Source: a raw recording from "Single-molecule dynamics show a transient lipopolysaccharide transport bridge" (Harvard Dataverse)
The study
The authors image single dye-labelled subunits (LptA, B, C, D or E) of the machine that carries lipopolysaccharide (LPS) from the inner to the outer membrane, in bacteria inferred to be live Escherichia coli. Other recordings in the collection use induced LptC variants or LpxC inhibition, with controls.

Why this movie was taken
It is one of many 0.1 s-per-frame tracking recordings, made so that the motion of each subunit can be measured. Here the labelled subunit is LptA, which is periplasmic (grey; tag and exact dye unknown). Cells are untreated, with no stimulus during the movie. 'LT23' in the file name is not explained. TIRF lights only the cell side next to the coverslip; cell outlines are not shown. There are 150 frames, 0.10 s apart, 0 to 15.2 s, the start of a 400-frame, 41 s recording. The crop is a spot-rich 30.7 µm square, 0.080 µm per pixel, smoothed, with static background subtracted and fixed contrast; the brightest objects saturate. There is no bleach or drift correction. Spots can vanish by bleaching, blinking or leaving the lit zone; some may be dye stuck to glass. Brightness and spot counts cannot be compared between movies.

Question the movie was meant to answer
How do individual LptA spots behave over time in untreated cells: do they move, how far, and how long does each stay visible?

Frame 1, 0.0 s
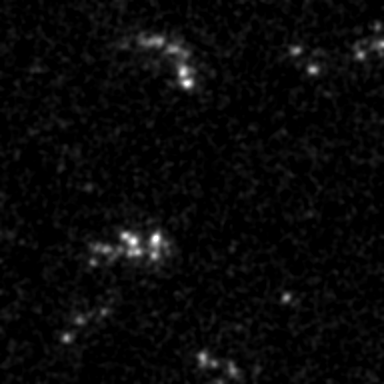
LptA is sitting, in this first frame, as discrete spots in a few groups, which suggests that at least some copies are confined enough to be imaged sharply. From other work, LPS is finished at the inner membrane, where LptB2FG uses ATP to extract it and pass it to LptC. LptA's β-jellyroll then joins LptC to LptD, forming a bridge whose groove shields the lipid chains across the watery periplasm; LptD and LptE insert LPS into the outer surface.

A freely diffusing periplasmic protein would probably travel about a micrometre in 0.1 s and smear into haze, whereas LptA docked in a bridge should move slowly with its membrane partners. The recording therefore probes how far LptA moves and how long it stays put, although bleaching can cut visits short.

Here LptA spots line up in a row of roughly 4 µm, plausibly one cell, and in an arc and a dense cluster each about 6 to 7 µm long, probably several adjoining cells or a long one. The brightest spots may hold several overlapping molecules. Isolated spots could be LptA in sparsely labelled cells or dye on glass. One frame cannot show whether any are bound; free, blurred LptA could be present but unseen.

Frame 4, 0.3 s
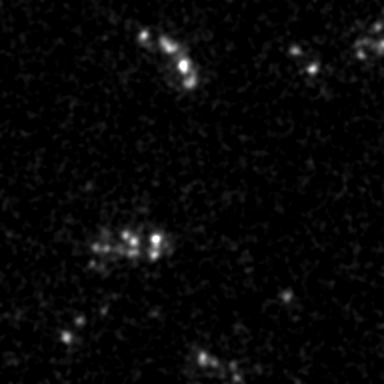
LptA appears to behave in two ways over these 0.3 s. Most copies hold still: the row of three spots, the separate pair and most bright spots in the dense cluster stay within roughly 0.1 µm. That is far less than free periplasmic diffusion would allow, so these copies are probably docked, for instance in bridges held by LptD, since outer-membrane proteins in other studies barely move. Dye on glass would look equally still.

In the arc, the LptA signal rearranges from frame to frame. The smeared band at its far end gives way to a compact spot, and a neighbouring spot stretches out, while the two at the other end shift by a few tenths of a micrometre and swap brightness. Steps this size would suit a protein drifting with an inner-membrane partner such as LptC, though this is a guess. Several overlapping, blinking molecules could mimic part of it, and no single copy can be followed with confidence there.

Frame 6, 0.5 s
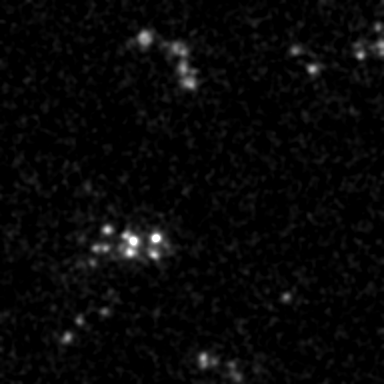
LptA in the dense cluster may be gaining a docked copy. A spot that was only faint haze at 0.3 s is sharp at 0.4 s and brighter at 0.5 s, within about 0.1 µm of the same place. Docking of a fast, blurred LptA molecule onto a bridge would look like this, but so would a dye recovering from a dark state, and two frames cannot separate them. Its steady neighbours, the separate pair and the row of three have still hardly moved, in keeping with long-lived attachment or, for the isolated spots, dye on glass.

LptA in the arc stays restless. Its brightest spot holds through 0.4 s, then loses most of its light within one frame, leaving a dimmer spot in place. That fits bleaching, blinking or departure of one of several overlapping copies, not necessarily bridge disassembly. The patch next to it shifts along the arc by nearly 1 µm over 0.2 s, probably LptA moving with a mobile inner-membrane partner, although exchange between molecules could mimic this.

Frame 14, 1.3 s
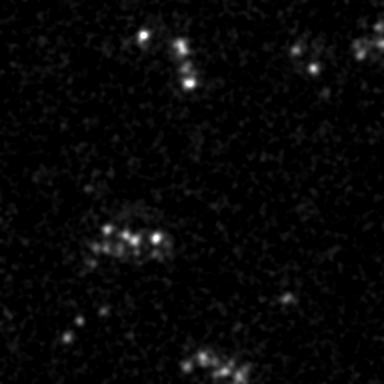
LptA in the dense cluster now splits into persistent and short-lived signals. Four spots along one side stay within about 0.1 µm throughout, like the row of three and the separate pair. A mean spread that small over about a second implies diffusion of only thousandths of a µm²/s, slow enough for copies anchored through LptD, or for dye on glass.

The brightest of the four falls back at 0.8 to 0.9 s, without moving, to the level it had before it flared at 0.5 s. An extra dye was therefore lit there for only 0.3 to 0.4 s, so a very brief binding or a blink fits better than bleaching of a long-standing copy. Along the opposite side, LptA flickers between sharp spots and haze, and one spot lit since the first frame holds until 1.2 s, then is nearly gone within one frame. Brief docking and release would look like this, but so would blinking or bleaching.

LptA in the arc mostly keeps its places from 0.6 s, so the earlier "restless" label was too broad. In the group cut by the field edge, more spots become visible, one only at 1.3 s; arrival and dye recovery are equally possible.

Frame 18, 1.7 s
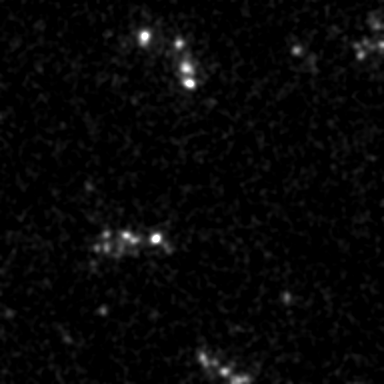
Several LptA signals end over this interval, adding to the visit lengths. In the row of three, the middle spot vanishes between 1.3 and 1.4 s, and one end spot holds its place until 1.6 s, then is almost gone. One of the separate pair fades where it stood and is nearly gone by 1.6 s. None visibly moves off first, so bleaching or blinking is at least as likely as LptA leaving a bridge; a freed copy would blur away just as abruptly. The row's stays of about 1.3 and 1.6 s are therefore probably lower limits on attachment, if these are bridges rather than dye on glass.

LptA in the dense cluster is less uniformly fixed than I said: three of the four persistent spots hold, but the fourth dims and ends about 0.4 µm away, by movement or exchange between neighbouring copies. In the arc, one spot flares at 1.5 s and drops to half at 1.6 s, while another, about 1.8 µm along, brightens through 1.7 s. One copy hopping between them is possible, but both sites were lit before and after, so overlapping, blinking copies are more likely.

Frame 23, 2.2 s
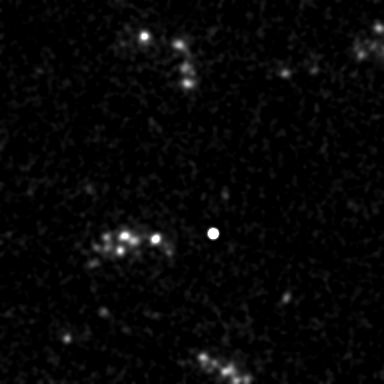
LptA at the row's end is lit again at 2.0 s, within about 0.03 µm of where it went dark, after only 0.3 s. A return that exact favours one blinking dye, on a fixed copy or on glass, over a release and a new docking, so its loss after 1.6 s was not a departure.

LptA in the dense cluster keeps most of its docked-looking copies: four spots along one side hold their places for another 0.5 s, which extends the visible stay of the steadiest sites past 2 s. On the opposite side, LptA haze condenses between 2.0 and 2.2 s into a compact spot. This could be a mobile copy docking onto a bridge, but dye recovery fits too.

In the arc, LptA loses brightness without leaving: one end spot dims from 1.9 s and its neighbour by about 2.1 s, both in place. Stepwise bleaching of overlapping copies probably explains this better than release.

Near the group at the field edge, a lone LptA spot ends between 1.9 and 2.0 s as another appears about 2 µm away. A free hop between docking sites is possible, but two separate molecules are likelier.

The very bright object alone at 2.2 s, absent at 2.1 s, is probably a contaminant or detector hit.

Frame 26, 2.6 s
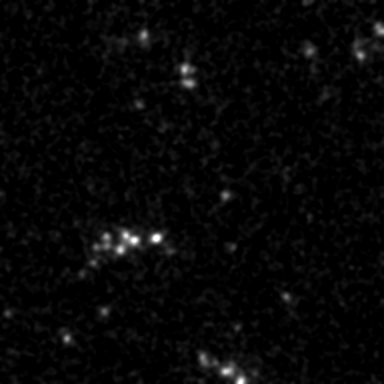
LptA in the dense cluster keeps its long-lived sites while one of them regains signal. This site had faded in place to a diffuse patch by about 2.0 s; it sharpens at 2.3 s, is among the brightest by 2.4 s, and stays within about 0.1 µm through 2.6 s. Its neighbour, about 0.7 µm away, dims only at 2.6 s, after the gain, so transfer of one copy between them is unlikely. A second labelled LptA docking beside the first, or a dark dye recovering, fits better.

In the arc, one LptA signal dims at 2.4 s, its remnant about 0.5 µm closer to the next spot, and is gone by 2.6 s. Drift is possible, but so is loss of the main copy, unmasking a fainter one.

Near the group at the field edge, single LptA spots appear at new places, 0.7 to 1.3 µm apart in successive frames. These are the best candidates so far for mobile LptA, although separate blinking molecules could mimic it.

The very bright object lasted one frame, consistent with an artefact.

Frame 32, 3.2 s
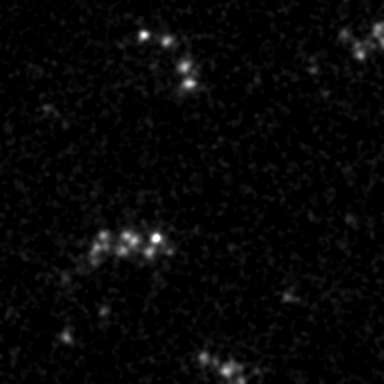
LptA in the arc now gives the clearest hint of a free phase between confined stays. The far-end spot weakens at 2.7 s, a spot about 1 µm away takes over at 2.8 to 2.9 s, and at 3.0 s both are replaced by a faint band over 4 µm long. By 3.1 s one spot is back at the first site and a second is forming about 2 µm away; both are sharp by 3.2 s. LptA diffusing through the periplasm, then docking, would explain this, so I earlier leaned too far toward blinking there. Several dim copies could also make the band.

Blinking is real competition: a lone spot disappears at 2.9 s, returns in place at 3.0 s and is gone at 3.1 s.

LptA in the dense cluster keeps its main sites, the brightest essentially fixed. A new neighbour about 1.3 µm from it appears only at 3.2 s, too recently to call docking.

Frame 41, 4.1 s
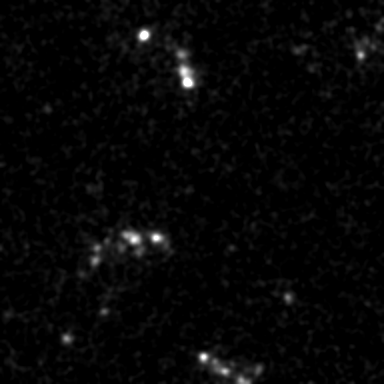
LptA in the arc now shows how varied the visits are. The spot I read as docking at 3.2 s shifts about 0.4 µm along the arc by 3.3 s and is gone by 3.5 s, so a stable bridge there looks unlikely. A brief or mobile association, perhaps with LptC, is my guess; bleaching could also have ended it. At both ends of the arc, LptA dims around 3.7 s and is bright again in place by 4.1 s. Overlapping copies that blink explain this best, although a new copy could be filling a vacated site.

LptA in the dense cluster stays within about 0.1 µm at its brightest site, but the neighbour that appeared at 3.2 s is gone by 3.5 s. Just over 1 µm beyond the cluster's tip, another spot holds from about 3.5 to 3.9 s, then fades. That could be a short docking. A lone spot fades, returns in place by 3.8 to 3.9 s and dims again, which favours blinking over repeated binding.

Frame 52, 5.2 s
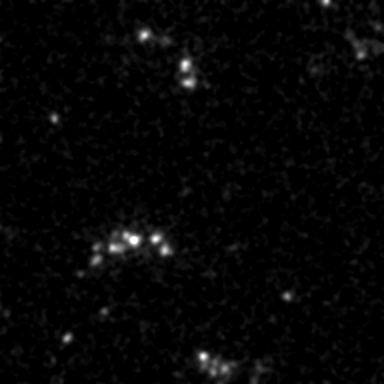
LptA in the arc goes through another loose-then-confined cycle, this time over a shorter distance. Two spots more than 1 µm apart at 4.3 s give way to a smear at 4.5 s, and by 4.7 s one sharp spot sits between them and stays within about 0.1 µm through 5.2 s. A copy sliding with a membrane partner and then docking would look like this, though one site fading as another brightens would too. The end spot beside it dims but stays put. At the far end, LptA weakens by 4.4 s and a spot appears about 0.5 µm along at 4.6 s, but at 4.9 to 5.0 s that spot and the original site are both lit. At least two copies are therefore present there, and one copy moving out and back cannot explain it.

A lone LptA spot holds its place from 4.4 to 4.8 s, is dark at 4.9 s and faintly back at 5.0 to 5.1 s, which looks like blinking. The spot about 1 µm away at 5.2 s could be a hop or a second molecule.

LptA in the dense cluster keeps its two brightest sites, extending their stays, but they change rank. One brightens at 4.7 s, and the other loses about a quarter of its light in one frame at 5.1 s, both in place, as single dyes lighting up and going dark within shared sites would do. A neighbour about 1.2 µm from one of them brightens clearly only at 5.2 s.

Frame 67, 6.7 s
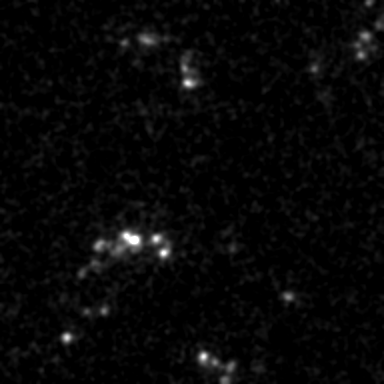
LptA at one end of the dense cluster goes through a confined-loose-confined sequence beside sites that do not move. The neighbour that brightened at 5.2 s stretches at 5.5 s, is weak and shifting at 5.7 to 6.1 s, condenses at 6.2 s and is sharp by 6.3 s, within about 0.2 µm of where it began. LptA coming off a bridge, wandering locally and docking again nearby would look like this. It is at least as likely that one copy was lost and a second arrived or recovered, since the signal cannot be followed through the haze. The cluster's two brightest sites hold, as expected of stable attachment, or of several copies sharing each site.

In a field-edge group, a sharp LptA spot switches on between 6.2 and 6.3 s and then stays within about 0.05 µm through 6.7 s, a clean candidate for docking. A weaker signal was there briefly at 5.5 to 5.8 s, so a recovering dye remains possible.

In the arc, the copy that looked docked from 4.7 s weakens in place by 5.9 s, a stay of roughly 1 s, while its end neighbour persists. The far-end LptA broadens into a dim smear by 6.7 s, suggesting movement or several weak copies. An isolated spot dims, then recovers in place, again favouring blinking.

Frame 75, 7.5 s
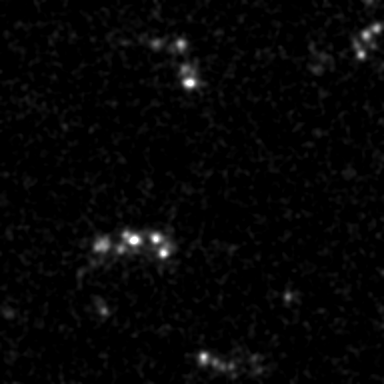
LptA in the arc gives another loose-then-confined sequence, over a larger distance. The far-end smear is almost gone by 6.8 s. At 7.0 s a faint spot appears nearly 3 µm along, and it brightens and stays within about 0.1 µm through 7.5 s. A freed copy could cover that distance by periplasmic diffusion and then dock, but loss of one copy and arrival or recovery of another is just as likely. The bright spot at the arc's other end dims at 6.8 to 7.0 s, then recovers in place.

In a field-edge group, LptA haze at 7.1 s sharpens at 7.2 s, weakens at 7.4 s and is diffuse again at 7.5 s, as a very brief docking, or slow passage through the lit zone, would look.

The row's end spot, lit in one place since 2.0 s, is still bright at 7.3 s and completely dark at 7.4 s, without drift. Its last stay was therefore about 5.3 s. A one-frame loss to background is what bleaching of the last dye looks like, though release or blinking would look the same. In the dense cluster the brightest site holds while its close neighbour flickers in place.

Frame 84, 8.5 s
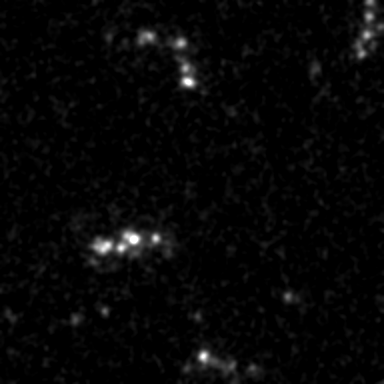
LptA at one end of the dense cluster ends a visit by loosening rather than simply going dark. The spot that condensed there at 6.2 to 6.3 s stays sharp through 8.3 s, stretches over roughly 0.5 µm at 8.4 s and is faint haze by 8.5 s, giving a visible stay of about 2 s. LptA leaving a bridge would look like this, but bleaching of the main copy could also unmask a weaker, mobile one. The brightest site nearby holds; the broad patch at the opposite end changes shape in place, as several overlapping copies would.

In the arc, LptA sharpens at 7.9 s about 1.3 µm from the dimmer spot seen at 7.5 s, holds within roughly 0.1 µm until 8.4 s, then broadens. A half-second docking is plausible; arrival of a different copy or dye recovery is too. Another spot beside the arc's middle lasts only from 7.8 to 7.9 s, too brief for a stable bridge. In the field-edge group, LptA gains a spot by 8.0 s that persists through 8.5 s, a possible new docking.

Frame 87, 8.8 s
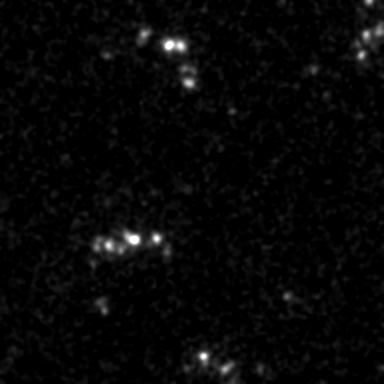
LptA in the arc gains a confined copy within one 0.1 s frame. Where 8.5 s shows only a faint shoulder, a sharp spot stands at 8.6 s, a little under 1 µm from a site already occupied. It stays within about 0.1 µm through 8.8 s and brightens past its neighbour. The patch roughly 2 µm away thins to haze in the same frame, as if a copy had left it, diffused and docked. But some signal condenses there again by 8.7 s, so dye recovery or an unrelated arrival is just as likely. The neighbour brightens at 8.6 s too, so more than one dye is probably changing.

Farther along the arc, one LptA spot loosens into a weak, two-lobed patch, fitting local movement or overlapping dim copies, while the end spot dims only at 8.8 s, in place.

LptA in the dense cluster keeps its brightest site. The broad patch at its far end resolves into separate signals, supporting the earlier reading of several overlapping copies.

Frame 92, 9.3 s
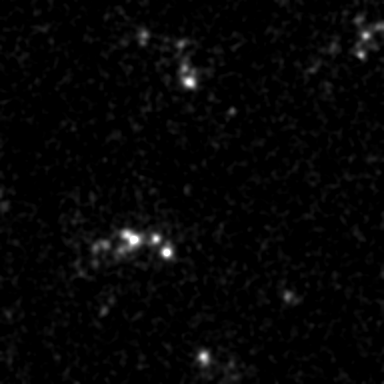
LptA in the arc ends the visit that began at 8.6 s. The copy stays within about 0.1 µm, peaks at 8.9 s, dims at 9.1 s and is gone by 9.2 s, so it was visible for about half a second. It neither drifts nor smears first, so bleaching, blinking and release into fast, unseen diffusion remain equally open. Its neighbour, a little under 1 µm away, weakens, partly recovers at 9.1 s, then fades. The end spot brightens again by 9.0 s in place, so its dimming at 8.8 s was not a departure.

At one end of the dense cluster, LptA goes from haze to an elongated patch at 9.1 s, a brighter spot at 9.2 s and a sharp one at 9.3 s. The new spot sits about 0.25 µm from where the earlier visit was held until 8.3 s, several times the scatter within that visit. A mobile copy settling at a neighbouring site, or on a partner that has itself moved, would look like this; so would a different dye recovering there. It is less likely to be the same fixed docking site used twice. At the opposite end, one LptA spot loosens into haze by 9.1 s, while the brightest site holds.

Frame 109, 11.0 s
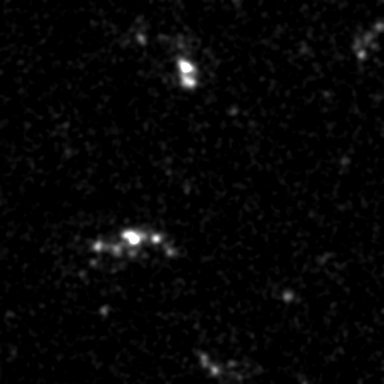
LptA in a field-edge group ends the cleanest single visit so far. The spot that switched on at 6.3 s keeps its place to within about 0.05 µm and a steady brightness through 9.3 s, then is gone at 9.4 s, a visible stay of about 3 s. Abrupt loss without drift fits bleaching or release equally, so this is a lower limit on attachment.

LptA at one end of the dense cluster completes another confined stay. The copy that sharpened at 9.3 s keeps its place until 10.4 s, about 1.1 s, then dims at 10.5 s to a weaker spot about 0.25 µm away, which is blurred by 10.8 s. Successive signals here stand about 0.25 µm apart, as LptA on a slowly moving partner or on closely spaced bridges might. A dim copy beside the site, uncovered when the brighter dye goes dark, would fit equally well. The brightest site still holds, while the opposite end shifts between haze, a pair and one spot, like several overlapping copies.

In the arc, LptA next to the steady end spot is weak through 10.7 s, then outshines it at 11.0 s, about 1.2 µm away. More than one dye may be arriving or recovering, and docking cannot yet be claimed.

In another field-edge group, a bright LptA spot dims in place by 9.9 s as weaker neighbours appear within 2 µm, probably separate molecules.

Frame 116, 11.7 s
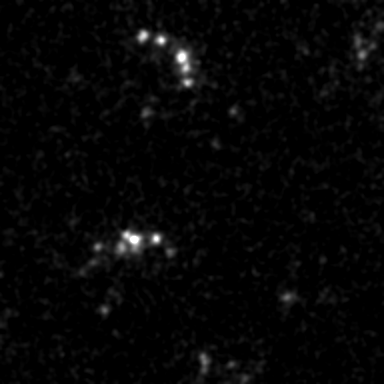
LptA in the arc passes through another confined-loose-confined sequence. The copy that outshone the end spot at 11.0 s stays bright at 11.1 s, but by 11.2 s a dim band about 3 µm long replaces it. By 11.4 s a sharp spot stands roughly 0.4 µm from the lost one and keeps its place through 11.6 s, then shifts about 0.3 µm as it brightens at 11.7 s. LptA leaving a site, diffusing locally and associating again would explain this, and the late shift suits a mobile membrane partner better than a fixed bridge. Loss of a bright dye, uncovering several dim copies, fits equally well, especially as a separate spot reappears at the old site by 11.6 s. The end spot beside it stays put.

Farther along, LptA smears at 11.4 to 11.6 s become two sharp spots about 1.4 µm apart only at 11.7 s, too recent to call docking.

LptA in the dense cluster keeps its brightest site and steady neighbour, while another spot beside them sharpens only at 11.1 to 11.2 s.

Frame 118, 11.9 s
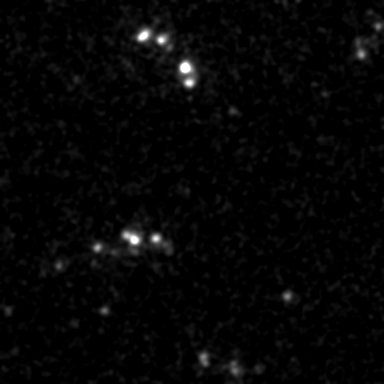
LptA in the arc gives up the site it had just settled on. The copy that shifted and brightened at 11.7 s is gone by 11.8 s, so that association was brief and does not look like a stable bridge. About 1 µm back along the arc, LptA at the site vacated at 11.2 s gains light gradually: weak at 11.7 s, stronger at 11.8 s, the brightest in the arc at 11.9 s. A released copy that diffused and re-docked there could explain this and would suit a reusable site. However, that site was already occupied before the other went dark, and the end spot beside it brightens too, so recovering dyes or separate arrivals are as likely.

Farther along, the two LptA spots that sharpened at 11.7 s hold to about 0.1 µm, consistent with docking but only 0.2 s old.

LptA in the dense cluster holds its main sites while the haze beside the brightest one thins. A faint streak past the cluster's end gives way to weak spots, one staying through 11.9 s, possibly mobile LptA slowing.

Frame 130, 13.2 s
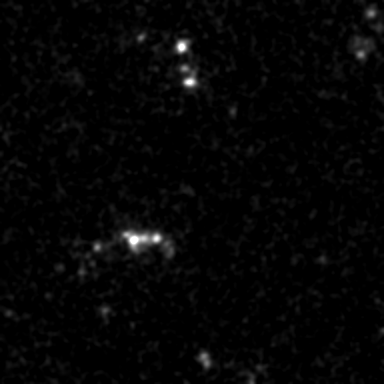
LptA in the arc gives the clearest case so far of slow travel. One of the two copies I called consistent with docking at 11.9 s holds still through 12.0 s, then moves toward the arc's middle in steps of up to about 0.35 µm, covering about 0.9 µm by 12.8 s, so a fixed bridge is unlikely for it. That pace implies roughly 0.1 to 0.2 µm²/s, far below free periplasmic diffusion but near the 0.3 to 0.5 µm²/s of a simple inner-membrane protein in other work (PMC4276291), so LptA riding with a partner such as LptC is plausible. Its light halves at 12.3 s, so a switch to a second copy is not excluded. At 12.8 s another spot sits about 1 µm ahead, and one sharp, brighter spot remains there at 13.2 s. The traveller may have joined that site, or gone dark. The site itself lit briefly at 12.1 to 12.2 s, so reuse or blinking is possible.

The arc's brightest LptA shifts about 0.3 µm at 12.0 s, then leaves only a dim remnant at 12.1 s, so release and bleaching are both open. The end spot stays fixed.

A lone LptA spot, present since the first frame, vanishes between 12.7 and 12.9 s without drifting. It held one brightness and stayed within about 0.1 µm for some 12.7 s, as a single dye would, on a very stable bridge or on glass. LptA in the dense cluster keeps its two main sites; signal fills the gap between them at 13.2 s.

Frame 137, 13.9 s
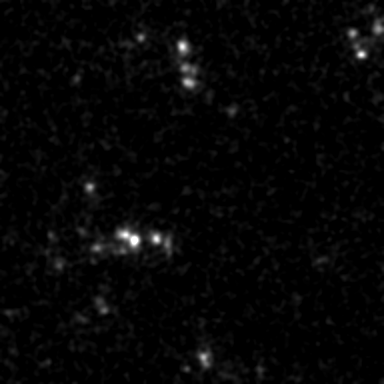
LptA in a field-edge group gains signal for about half a second at a site that was already occupied. A spot has stood there, at one brightness, since the first frame; at 13.4 s it steps up by more than half, and it stays sharp and within about 0.05 µm through 13.9 s. A second labelled copy docking beside the first would look like this, and so would a dark dye recovering. The haze around it at 13.2 to 13.3 s could be that copy before it settled, but it cannot be followed in. A further copy, nearly 2 µm away, sharpens at 13.6 s.

An isolated LptA spot appears at 13.8 s, over 4 µm from the dense cluster, where nothing was lit before, and is bright and sharp by 13.9 s. It could be LptA docking in another cell, or dye landing on glass.

LptA between the dense cluster's two main sites makes a shorter visit: it drifts about 0.3 µm toward one of them, dims at 13.5 s and is gone by 13.7 s. A brief, mobile association fits; bleaching could have ended it. The main sites themselves hold.

In the arc, LptA at the site the traveller reached dims at 13.3 s, broadens into two lobes at 13.5 s and is compact again by 13.7 s. At least two copies may share that site, so the traveller's arrival there remains possible but unproven.

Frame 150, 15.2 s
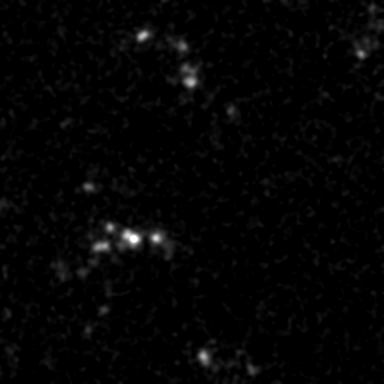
LptA at the isolated site that lit at 13.8 s stays there to the end, within about 0.1 µm and dimming slowly, a visible stay of at least 1.4 s. It arrived from darkness with no track leading to it, so docking of a fast, unseen copy, dye recovery and dye on glass all remain possible.

In the field-edge group with the half-second gain, the site drops back by 14.1 s to about its earlier level and stays lit through 15.2 s. The extra copy or dye left and the standing one remained. The second copy, nearly 2 µm away, is gone by 14.1 s, a stay of about half a second.

LptA beside the steady spot near the other field edge is lit mainly at one place at 14.1 s, at another about 2.5 µm away at 14.5 s, at the first again at 15.0 s and near the second at 15.2 s. One free copy hopping between docking sites could do this, but both are lit at 14.8 s, so separate blinking or arriving molecules are likelier.

In the arc, LptA at the far end brightens from about 14.8 s, staying within roughly 0.2 µm, as the next spot, over 3 µm away, weakens. That spot had already dimmed by 14.3 s, so transfer of one copy is doubtful.

LptA in the dense cluster keeps both main sites to the end, which favours stable bridges or several copies per site, with dye on glass still not excluded. A new neighbour at 15.1 to 15.2 s is too recent to call docking.

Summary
LptA carries LPS across the periplasm by docking between LptC in the inner membrane and LptD in the outer one (PMC8727689). Free LptA should blur within a frame, while docked copies should stay sharp.

LptA signals behaved in mixed ways here. The dense cluster's two main sites, the arc's end spot, one spot in each field-edge group and the row's faint inner spot were lit at much the same places nearly throughout, as copies in bridges would be, or dye on glass. Brightness at several of these stepped up and down in place, so many sites probably hold more than one dye.

Other LptA made shorter visits: about 0.5 s in the arc (8.6–9.1 s), about 2 s and 1.1 s at the cluster's end (6.3–8.3 and 9.3–10.4 s), and about 3 s in a field-edge group (6.3–9.3 s). Some were bordered by haze (5.5–6.2 s), and one copy probably moved along the arc (12.1–12.8 s).

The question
The movie answers this partly. Most LptA spots that last about 0.8 s or more barely move: the median diffusion is roughly 0.004 µm²/s, close to the measurement floor, and about 6% exceed 0.05 µm²/s. By the same measure, LptE in a companion recording was almost all immobile, whereas over a quarter of LptC exceeded 0.05 µm²/s. Sharp LptA therefore looks more like an outer-membrane subunit than a freely moving inner-membrane one. The best candidate for travel covers about 0.9 µm by 12.8 s, roughly 0.1–0.2 µm²/s if it is one molecule.

Visible stays run from one frame to about 3 s for spots seen both arriving and leaving. Some steady spots last longer before vanishing in a step, about 5.3 s at the row's end and 12.7 s for one lone spot, and several sites stay lit to 15.2 s.

It does not give true binding times. Bleaching and blinking cut stays short, as the row's end spot shows by going dark for 0.3 s and returning at 2.0 s. Dye on glass is real: in another LptA recording with cell outlines, about one in ten lasting spots lay outside them, although those outlines were taken 20 s earlier. Free LptA was never directly followed.

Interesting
1. LptA signal returns in two ways. The row's end relights within about 0.03 µm, as one blinking dye would. The cluster's end relights about 0.25 µm from its earlier place (9.3 s), which suggests a neighbouring site, a moved partner or another copy. Re-docking on one bridge is not shown. Two-colour imaging with LptD, plus blinking measured in fixed cells, could separate these.

2. LptA may have a third state, slower than free diffusion yet not fixed (the arc, 12.1–12.8 s). It could be riding with LptC. Confidence is low to moderate, from one track in a crowded region whose brightness halves on the way. Sparser labelling, two-colour tracking with LptC, and mutants that weaken the LptA–LptC contact would test it.

3. LptA's two brightest lasting sites lie nearly 2 µm apart within one cluster, and each gains or loses light in steps (4.7 and 5.1 s) without moving. They might hold several neighbouring bridges, making local LPS delivery spots. Confidence is low, since dye on glass could also look fixed. Counting bleaching steps, imaging cell outlines and checking unlabelled-strain controls would help.

